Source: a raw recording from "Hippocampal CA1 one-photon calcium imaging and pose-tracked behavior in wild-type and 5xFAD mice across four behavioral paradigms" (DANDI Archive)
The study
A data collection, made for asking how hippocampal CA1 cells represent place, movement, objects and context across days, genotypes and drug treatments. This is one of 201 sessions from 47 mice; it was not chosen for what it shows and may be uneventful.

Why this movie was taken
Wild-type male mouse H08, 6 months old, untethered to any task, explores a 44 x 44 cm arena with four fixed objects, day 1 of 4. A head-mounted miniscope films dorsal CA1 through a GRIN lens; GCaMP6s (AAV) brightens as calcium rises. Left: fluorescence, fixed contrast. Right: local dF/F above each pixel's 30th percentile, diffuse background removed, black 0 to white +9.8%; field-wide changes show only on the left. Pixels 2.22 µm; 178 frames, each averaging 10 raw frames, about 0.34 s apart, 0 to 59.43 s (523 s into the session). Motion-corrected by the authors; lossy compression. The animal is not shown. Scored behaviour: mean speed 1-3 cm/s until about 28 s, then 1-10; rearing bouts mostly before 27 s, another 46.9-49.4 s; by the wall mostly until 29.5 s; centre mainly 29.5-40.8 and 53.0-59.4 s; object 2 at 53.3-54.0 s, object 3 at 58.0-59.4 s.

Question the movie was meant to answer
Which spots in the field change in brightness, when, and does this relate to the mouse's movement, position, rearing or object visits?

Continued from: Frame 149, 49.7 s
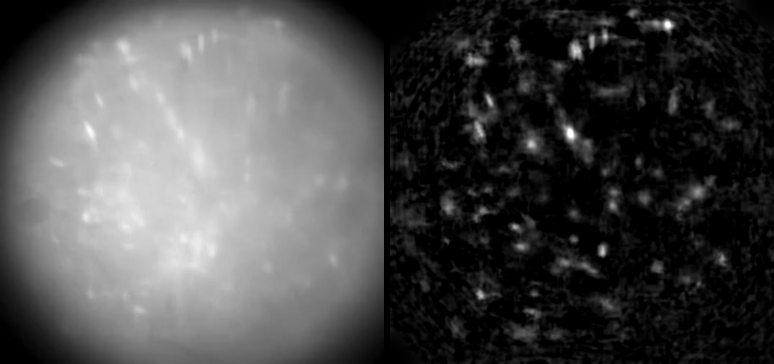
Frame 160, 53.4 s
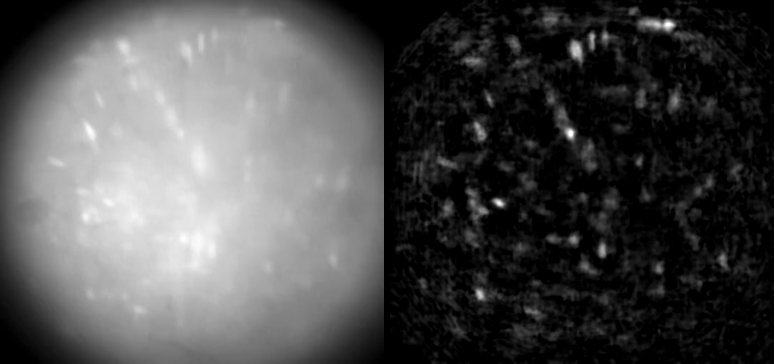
After the rear ends, CA1 keeps one strong response building for a while and recruits a second in the left cluster, while surrounding activity thins. The chain site's raw signal is still creeping up until about 51.0-51.4 s, nearly two seconds after the rear and corner stay, so some firing outlasted both. It then declines to about three quarters of its peak by 53.4 s; that later brightness needs only slow decay. A response tied strictly to the rear or the corner is therefore less likely.

In the left cluster, a cell absent at 49.7 s is bright by 50.4 s, peaks near 51-52 s with a distinct raw spot, then eases slowly, as expected of a burst followed by calcium clearance. A ragged patch beside it builds from 51.0 s, perhaps neighbours or neuropil. The haloed spot left of the chain and the right-flank patch fade.

The chain above its bright site strengthens again from 52.0 s, and the bar at the upper-right margin re-brightens; a focus change could contribute to both. These changes precede centre entry at 53.0 s and object 2 contact at 53.3 s, so neither triggered them.

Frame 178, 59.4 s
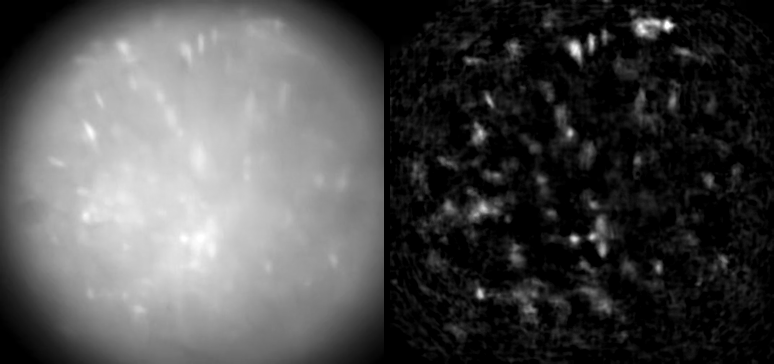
CA1 lets the post-rear responses decline and recruits cells in the lower field as the mouse crosses the centre. The left-cluster cell dims gradually to about half its peak near 57 s, and the chain site fades more slowly, both consistent with slow clearance.

In a side-by-side pair just left of the column, the left member peaks near 54.4 s, at the end of object 2 contact (53.3-54.0 s), and fades while the right brightens by 56.4 s and stays bright to 58.4 s, with a clear raw spot. These opposite trends favour separate cells. A column cell gains a bright neighbour above it by 58.4 s. Soft patches below, from 56.4 s, are probably out-of-focus cells or neuropil.

The pair's rise precedes object 3 contact at 58.0 s. Several other sites start within about half a second before it: the column neighbour, a broadening at the upper-right margin, and a small lower-left cell last seen near 12 s. The left-cluster patch starts clearly during contact, from 58.8 s; object, place or chance could explain it. Across this minute CA1 activity turned over cell by cell, but single behavioural coincidences cannot establish tuning.

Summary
Dorsal CA1 pyramidal cells fire sparse bursts under CA3 and entorhinal drive, restrained by interneurons. Each burst admits calcium, which GCaMP6s reports quickly but loses slowly: isolated transients in this mouse take about 4 s to halve. Here, a small and changing set of cells was active at any time.

The clearest population event came early: some 29 of about 140 responding spots switched on between 2.4 and 3.3 s, twice what independent timing allows. A broad upper-edge source, about 105 µm wide, then built up until about 7 s and faded in place. The lower-edge cell fired abruptly at 0.3, 7 and 22.5 s. A second left-flank burst rose near 18.5 s and was nearly gone by 25.5 s, and a smaller group switched on together at 25.2-26.2 s, during a rear.

As the mouse sped up and left the wall, one left-cluster cell rose from about 28 s, peaked by 30 s and fired again near 34 s. Central cells followed during the first centre visit. A cell above the centre rose during a rear in a corner and kept rising for nearly two seconds after it. Lower-field cells followed by 58 s. From about 28 s a dozen resting-bright cells, many elongated and in the upper field, gained contrast together and slowly; this probably reflects a focus or optical change rather than firing.

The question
Partly answered. The movie shows clearly which spots changed and when: the early burst (3.7 s), the upper-edge source and lower-edge cell (9.1 s), the lower-edge cell again (25.5 s), the right-of-centre cell and bent bar (38.9 s), and the side-by-side pair near the column (59.4 s).

Field-wide raw haze loosely followed movement: it averaged 9% higher after 28 s, when the mouse was faster, fell as it slowed at 38-40 s, and correlated with speed in 2 s steps (r = 0.65; 0.83 in this mouse's next-day clip, 0.71 and 0.37 in two other mice). Within each half of this clip the link is weak. Neuropil activity, blood flow or focus could cause it.

Links for single cells remain unproven. Spots did not switch on more often during rears (about 3.8 per second against 4.2 outside). The best coincidences are the left-cluster rise near the 28 s speed increase, which began before centre entry at 29.5 s, and the chain site from 46.7 s, where rear and corner stay coincide. No strong response clearly began with object 2 contact; several small sites rose around object 3 contact. Each coincidence with centre, corner or object was seen once, without a visible path.

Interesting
1. The lower-edge site fired three times, each during a rear or within about half a second of its end, while the mouse was slow and mostly by the wall. Other rears passed without a burst. It could be one place cell revisited, or a cell tied to part of a rear. That it is one cell is very likely; the cause is unknown. Test by aligning all its transients in the session with position and rear onset and offset.

2. Fades here are slow, about 4 s to half in this clip and in the same mouse the next day, against about 2 s in two other mice. Long brightness alone therefore does not show sustained firing: the central cell rose from about 3 to 7 s, then mostly decayed over more than ten seconds, while the left-flank cell showed repeated steps. High indicator content buffering calcium is one possible reason; it is a guess. Test with spike inference using this mouse's own decay, or with electrophysiology.

3. The 2.4-3.3 s burst suggests shared drive in a slow, non-rearing mouse. A sharp-wave ripple is possible, but CA1 also synchronises outside ripples during exploration (PMC12517686). Shared input is well supported; its type is unknown. Test with a simultaneous field recording. By contrast, true place clustering among the nearby left-cluster cells is unlikely, since two-photon work finds no such topography (PMC12933062); mixed signals should be excluded first.

